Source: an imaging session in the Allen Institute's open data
# Coarse above, fine below: two depths of visual cortex in a running mouse

The upper layers of mouse primary visual cortex are often treated as one sheet. In this mouse, excitatory cells at two depths, nominally 90 µm apart and looking at the same part of the screen, differed markedly. The shallower cells were mostly quiet and tended to prefer broad stripes. The deeper cells were about three times as active and tended to prefer stripes a little over half as wide.

Both depended on what the animal was doing. While she stood still, a large moving pattern did not raise the average activity at either depth. While she ran, the same pattern excited both. The influence also went the other way, because the patterns made her brake.

## The circuit and the experiment

Visual signals travel from the retina through the thalamus to the primary visual cortex (V1), arriving most densely in layer 4. Excitatory cells in layers 2 and 3 combine this input with local inhibition, signals from other cortical areas and signals about arousal, then send the result to higher visual areas. The Cux2 gene marks excitatory cells of these upper layers, including layer 4. Here those cells made GCaMP6f, a protein that brightens when spikes let calcium in. Activity is given as the percentage change in fluorescence (ΔF/F).

A 136-day-old female mouse was imaged for 68 minutes at four sites in V1, called A to D here. Each site was 400 µm wide and was sampled about 11 times a second at two depths. The recording yielded 513 "shallow" cell bodies at a logged depth of 149–166 µm and 343 "deep" ones at 234–254 µm. Site A gave only eight deep cells, in tissue so sparsely labelled that it may lie beneath the Cux2 layers. The deep cells elsewhere could belong to layer 3 or 4.

The mouse had no task. She was head-fixed on a disc and ran for 72% of the time, typically at 37 cm/s, covering about a kilometre. For ten minutes she saw small striped patches at 81 positions. She then saw 100 different large drifting gratings, 15 times each, for one second with 1.25 seconds of blank grey screen between them. The gratings combined four directions (45° apart, so never opposite), five stripe widths (0.02 to 0.32 cycles per degree) and five drift rates (1 to 15 Hz). The logged stimulus times lagged the real responses by one second throughout, and all times below allow for this.

The standard properties of V1 were present. The patches revealed a receptive field, a preferred place on the screen, in 41% of cells, and well-defined fields were about 20° wide. Two thirds of cells (576) were tuned, meaning that they distinguished among the gratings better than chance. Of these, 314 repeated their tuning well enough across separate halves of the trials to be called reliable. Statements about a cell's preferred grating refer to this group.

## Two depths, two ways of working

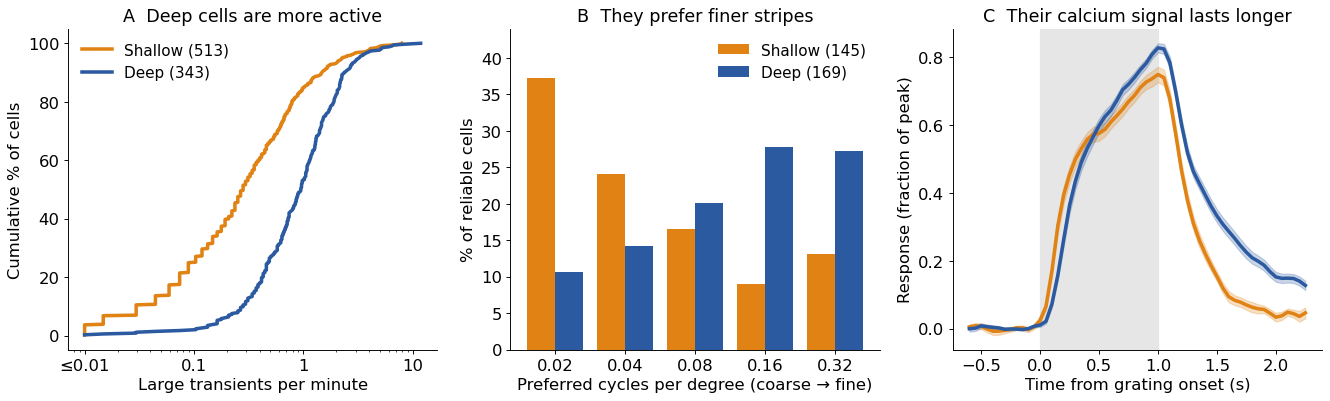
**1. Activity is sparse everywhere, and sparsest near the surface.** The median shallow cell produced 0.28 large calcium transients per minute, and the median deep cell 0.95 (left panel). A large transient here is a brightening of at least 50%, probably a burst of spikes. A quarter of shallow cells produced fewer than one in ten minutes, against 2% of deep cells. The gap was as wide among the cells with the cleanest signals. Deep cells were also more often tuned, 83% against 57%.

The median transient reached about 110%, and one in a hundred exceeded 770%. The busiest tenth of the cells produced 40% of all transients. During an average grating only 14 of the 856 cells began one, and a typical reliable cell gave more than half its best response to just three of the 100 gratings. Yet the population's response on a single held-out trial identified the exact grating 67% of the time, where chance is 1%.

Being quiet did not make the shallow population a poor witness. Although its typical cell was less dependable, it held most of the very best. The grating explained more than half of the trial-to-trial variance in 22 shallow cells and two deep ones, or 36 and ten when judged from inferred spiking.

Other work found that the responsive fraction nearly doubles from upper layer 2 to layer 4 in anaesthetised mice (O'Herron and colleagues, 2020). One possible reason is that deeper cells receive more direct feedforward drive, while shallow cells sit further from threshold and fire only for a close match. Part of the difference here could be selection, because silent cells may be harder to find in the deeper images.

Deep signals also rose about 40 ms later and lingered (right panel). One second after the preferred grating ended, 16% of the response remained in deep cells and 6% in shallow cells. This need not mean later or longer firing. Deep cells had less distinct dark nuclei, which can accompany a heavier load of indicator and a slower signal.

**2. Shallow cells lean towards coarse stripes and deep cells towards fine ones.** Among reliable shallow cells, 61% preferred one of the two coarsest gratings and 22% one of the two finest. Among deep cells the proportions were reversed, 25% and 55% (middle panel). Within sites B, C and D, the shift averaged about 0.8 octaves. One octave is a halving of stripe width. The shift was firm at site C, 1.2 octaves, and smaller and less certain at B and D, about 0.6 each.

The two depths therefore carried complementary information. Groups of 300 shallow cells identified the coarsest gratings on 58% of trials and the finest on 32%. Equal groups of deep cells scored 39% and 55%.

The difference held in both halves of the session, during running and during rest. It was the same with or without correction for the glow of surrounding axons and dendrites, the neuropil. It also held among cells with clearly dark nuclei, where 22% of shallow and 60% of deep cells preferred fine stripes.

The simplest explanation would be that deep cells have smaller receptive fields, but there was no sign of this: the median width was 21° for deep cells and 19° for shallow cells, although the coarse patches could hide a difference. The two depths may instead differ in the structure within the field. One guess is that deep cells inherit narrow light and dark subregions from their feedforward input, while shallow cells pool those signals or draw more on coarse ones arriving in layer 1.

## Running and seeing affect each other

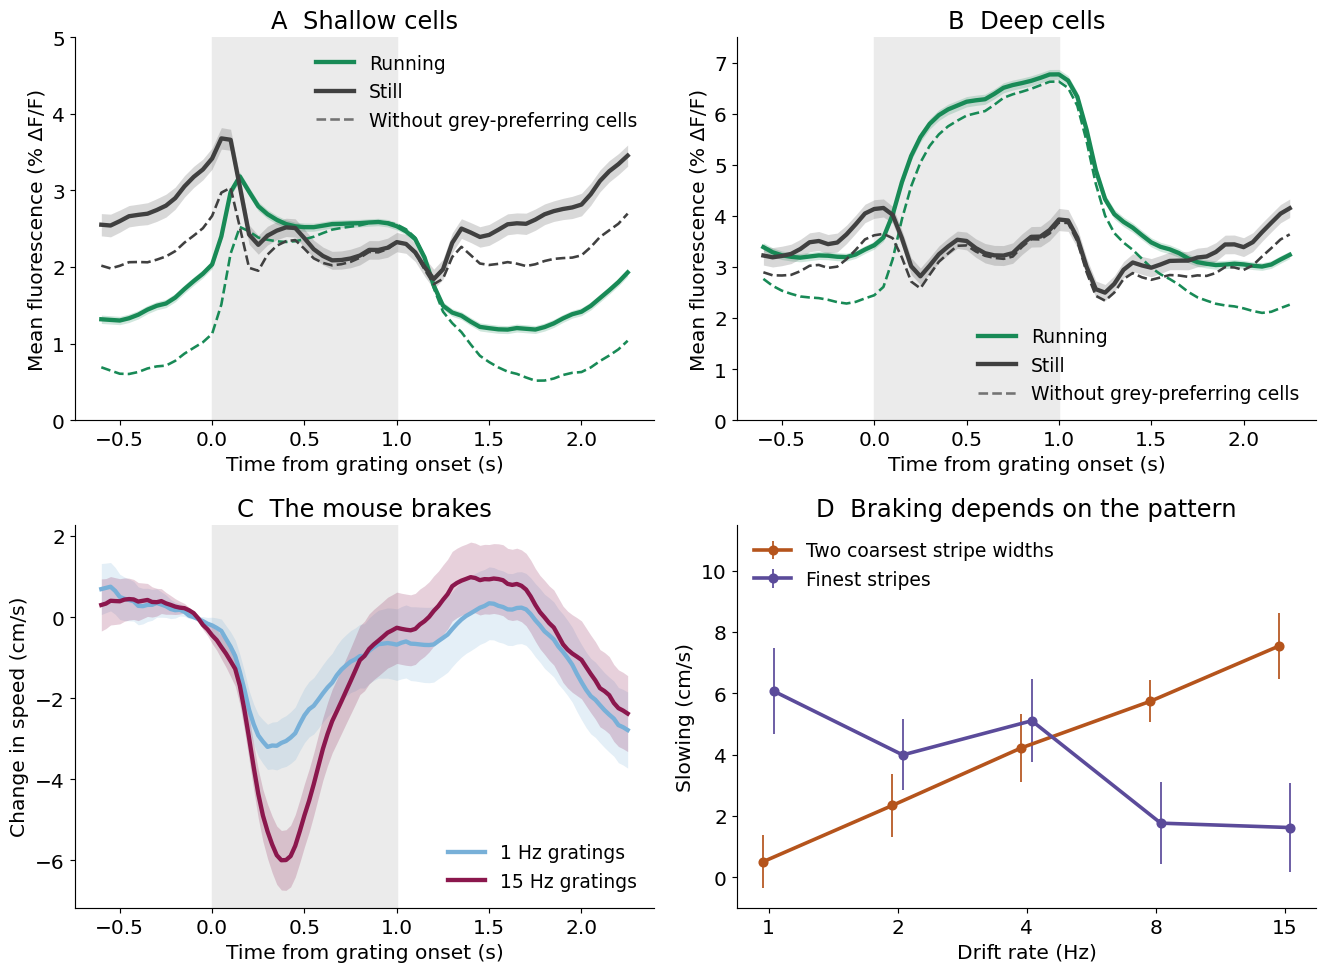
**3. Running decides whether a large pattern excites the population.** Averaged over all gratings, shallow cells brightened by 1.1% during running and dimmed by 0.7% during rest. Deep cells brightened by 3.1% during running and barely changed during rest (−0.2%). These averages are small because few cells answer any one grating, but they rest on 1,053 running and 271 still trials. The one well-populated exception was the deep population at site D, which was excited in both states.

The dimming at rest came mostly from a minority. About 4% of shallow cells preferred the grey screen (finding 7), and gratings suppressed them equally in both states. The other shallow cells brightened by 1.6% during running and barely changed during rest (−0.1%, dashed lines in the upper left panel).

Running worked differently at the two depths (upper panels). In shallow cells, it mainly quietened the grey intervals, lowering the mean rate of transients from 0.68 to 0.46 per minute. During a grating the rate was 0.60 in the running mouse and 0.48 in the still one. Over the whole session, shallow cells were about equally active in both states, so running changed when they fired more than how much. In deep cells, running mainly enlarged the response. A grating nearly doubled their rate during running, from 0.90 to 1.73 per minute, and did not raise it during rest.

Individual cells still answered their preferred gratings at rest. Running multiplied those responses by 2.0 in shallow cells and 3.7 in deep cells. The gap narrowed to 1.7 against 2.4 when preferences were defined from still trials alone, and it was nearly absent at site D. The population also told the four directions apart better during running, 77% correct against 58% for equal numbers of trials. Rest came mostly late in the session, but the response differences held when running and rest came from the same period.

Small patches give a clue to the mechanism. A patch on the local receptive field excited cells about equally during running and rest (2.7% and 2.3%). Large gratings with the same stripe width gave +1.6% and −1.2% over the same early interval. The still cortex could therefore be excited, but a large pattern may have recruited enough inhibition to cancel the excitation. Running is known to weaken this suppression from the surround (Ayaz and colleagues, 2013), a plausible cause here. The two kinds of stimulus came in separate blocks, however, and without a pupil measurement running cannot be separated from arousal.

Running has been reported to favour cells tuned to fine stripes (Mineault and colleagues, 2016). Here the deep population both preferred finer stripes and gained more, but within a depth the rule failed. Fine-preferring and coarse-preferring cells gained equally in the shallow population (2.0 each), and the fine ones gained no more in the deep population (3.6 against 4.8).

**4. The mouse brakes when a grating appears, hardest for broad, fast stripes.** Within about 0.4 seconds of grating onset, the running mouse slowed by 4.4 cm/s from about 37 cm/s (lower left panel), compared with 0.7 cm/s at random moments. She slowed on 76% of running trials, against 53% of random moments. The reaction weakened from 18% of her speed in the first fifth of the gratings to 10% in the last fifth, but it survived 1,500 presentations. She usually recovered within a second, except after the coarsest stripes, which left her about 5 cm/s slower even after they had gone.

On average, braking grew with drift rate, from 3.1 cm/s at 1 Hz to 5.9 cm/s at 15 Hz. Coarse stripes drove this trend, from 0.5 to 7.5 cm/s, while the finest reversed it, from 6.1 to 1.6 cm/s (lower right panel). The average cortical response fell with drift rate, from about 2.5% to 0.6%, and across all 100 gratings it was weakly opposed to braking (correlation −0.3). Across repeats of the same grating, the two were almost unrelated. So the total output of these cells is unlikely to set the reaction, and braking is unlikely to be what the cells were reporting.

Sudden light makes running mice pause through a pathway involving the superior colliculus, a midbrain visual centre that V1 can influence (Liang and colleagues, 2015). A mild version of that reflex is a reasonable guess here.

## What depends on place

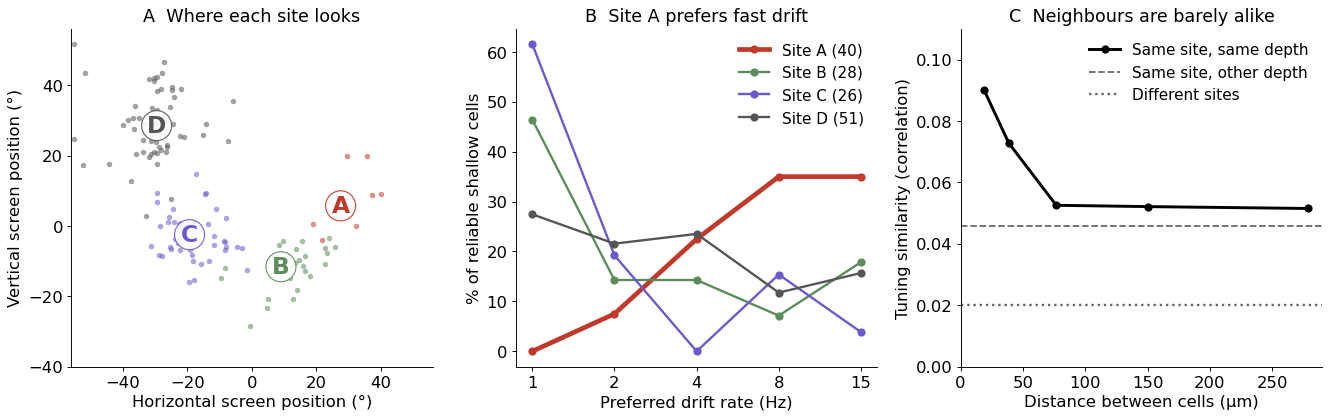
**5. Shallow cells at one site favour fast motion.** The four sites looked at different parts of the screen (left panel, where each dot is one cell's receptive field). By the usual screen convention, site A looked furthest to the side. Of its 40 reliable shallow cells, 28 preferred drift at 8 or 15 Hz and none preferred 1 Hz. At the other three sites, only 26 of 105 preferred the fast rates and 43 preferred 1 Hz (middle panel). The median preferred speed was 200° per second at site A and 50° per second elsewhere.

This was not a by-product of stripe width. Among cells preferring coarse stripes, 82% preferred fast drift at site A and 21% elsewhere. Nor did it require running, since 68% of site A's cells preferred fast drift in the still mouse. The surrounding neuropil responded weakly, and best to slow drift, so the cells did not borrow their preference from background light. They might draw on fast thalamic inputs, which were unlabelled here.

It is tempting to link this to locomotion, because scenery sweeps past fastest at the side of a running animal. But a single site cannot establish a gradient, and the other three did not form one. The few deep cells at site A responded best, on average, to slow drift. The site could be a local patch of fast cells, or could lie near the border of a neighbouring visual area.

**6. Neighbours are barely alike, while a few distant cells are near twins.** Tuned cells less than 25 µm apart had a tuning correlation of only 0.09, where a cell compared with itself on separate trials scored 0.47. Similarity fell to 0.05 by 50–100 µm and stayed there across the site (right panel). It was nearly as high between the two depths of one site, and fell to 0.02 between sites. Shared trial-to-trial fluctuations were likewise weak, falling from 0.06 between close neighbours to 0.03 further apart.

This matches the weak clustering, over about 40 µm, described by Ringach and colleagues (2016). Shared input from nearby axons could produce it, although light leaking between adjacent cells may contribute.

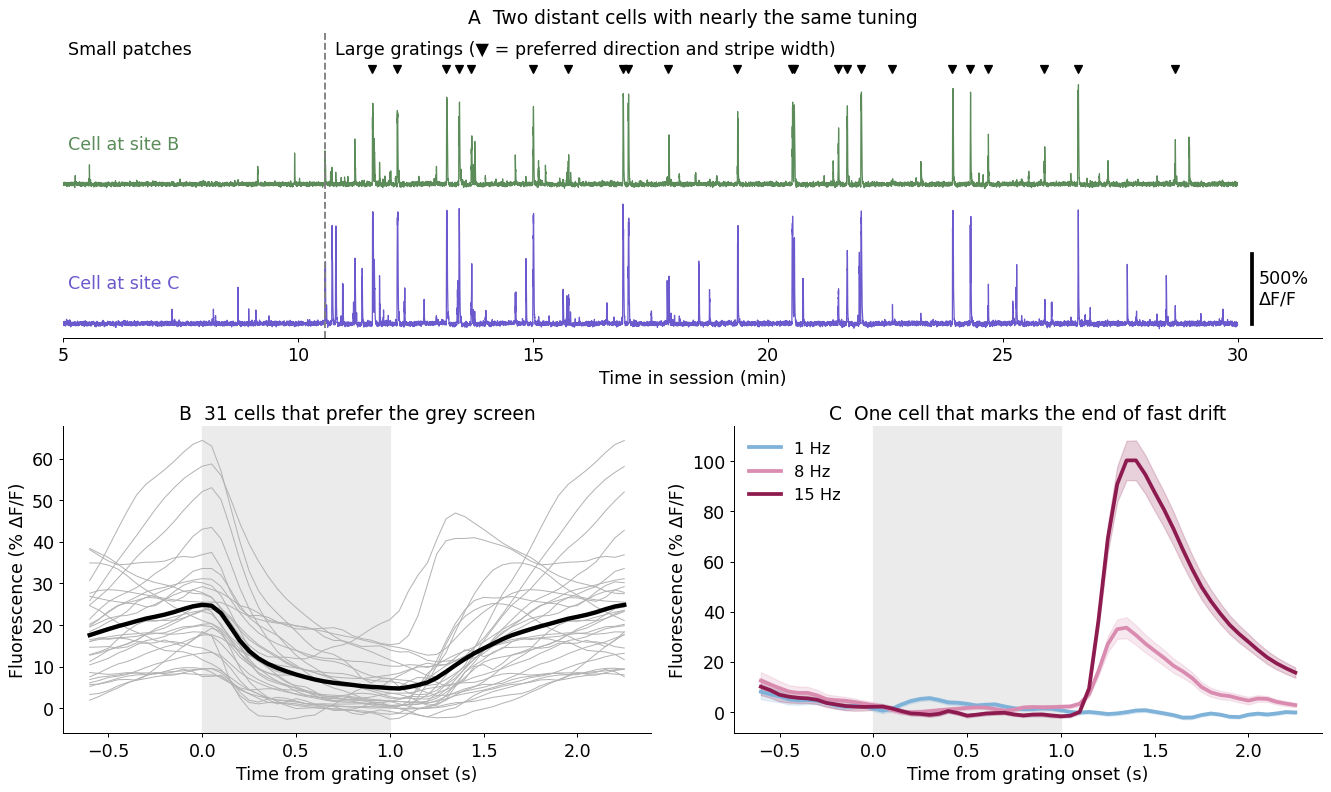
The most alike of some 280,000 pairs spanning two sites lay at B and C, whose views of the screen were 30° apart (top panel). Their activity correlated at 0.87 over the session, against almost zero for a typical pair. Both preferred stripes of 0.04 cycles per degree drifting at 2 Hz in the direction that, by convention, runs from front to back. They brightened by about 410% and 510% on average. They answered their three best gratings on 96% and 100% of trials, whereas a typical reliable cell answered its best grating about one time in three.

They were not one cell seen twice. During the small patches, which could not drive both at once, their correlation was 0.02. They probably apply the same narrow filter to different parts of the scene, and running tripled the responses of both. A large uniform pattern and a shared state could thus lock them together without any connection.

## Cells that signal absence

**7. Some of the busiest cells prefer a blank screen, and a few report what has just vanished.** Thirty-one cells, 3.6% of the total, were strongly suppressed by gratings (lower left panel). Their mean signal fell from about 24% to 5% during the grating and climbed back through the grey interval. They were as unselective as the excited cells were selective: the median one dimmed for 94 of the 100 gratings. With about four large transients per minute, they were eight times as active as the median cell.

Their climb before each grating could look like anticipation. But they stayed about as active through the final minute of the recording, after the gratings had stopped, so release from suppression is the simpler reading. Running did not affect them uniformly. It at least doubled the grey-screen activity of 13 of them and roughly halved it, or more, in eight.

Fourteen cells, ten of them from this suppressed group, gave a repeatable burst after particular gratings ended. Twelve showed little or no excitation while those gratings were on. One deep cell stayed silent during 15 Hz gratings of intermediate stripe width, then brightened by about 100%, peaking 0.4 seconds after they disappeared (lower right panel). It did so for all four directions and on two thirds of such trials, compared with 1% of trials at 4 Hz or slower. The neuropil around it changed by only 1%. Another deep cell burst mainly after the finest stripes.

Layer 2/3 is known to contain many excitatory cells that prefer low contrast, and inhibitory cell types with opposite contrast preferences are thought to regulate them (Millman and colleagues, 2020). The grey-preferring cells may be the extreme of that population, held down by inhibition that pools over almost all patterns. The selective bursts need something more specific, perhaps a rebound from tuned inhibition, or excitation that outlasts it.

## What this session suggests

In this one mouse, the meaning of activity in upper V1 depended on depth, place and behaviour. Depth shifted the preferred stripe width by a little under an octave, shallow cells at one site preferred speeds four times higher than the rest, and large patterns raised average activity only during running. The depth difference in stripe width ran the same way at three sites, though with unequal strength. The two depths were imaged through different optical paths and their layers were not confirmed anatomically. Other animals must show whether coarse above and fine below is a general rule.

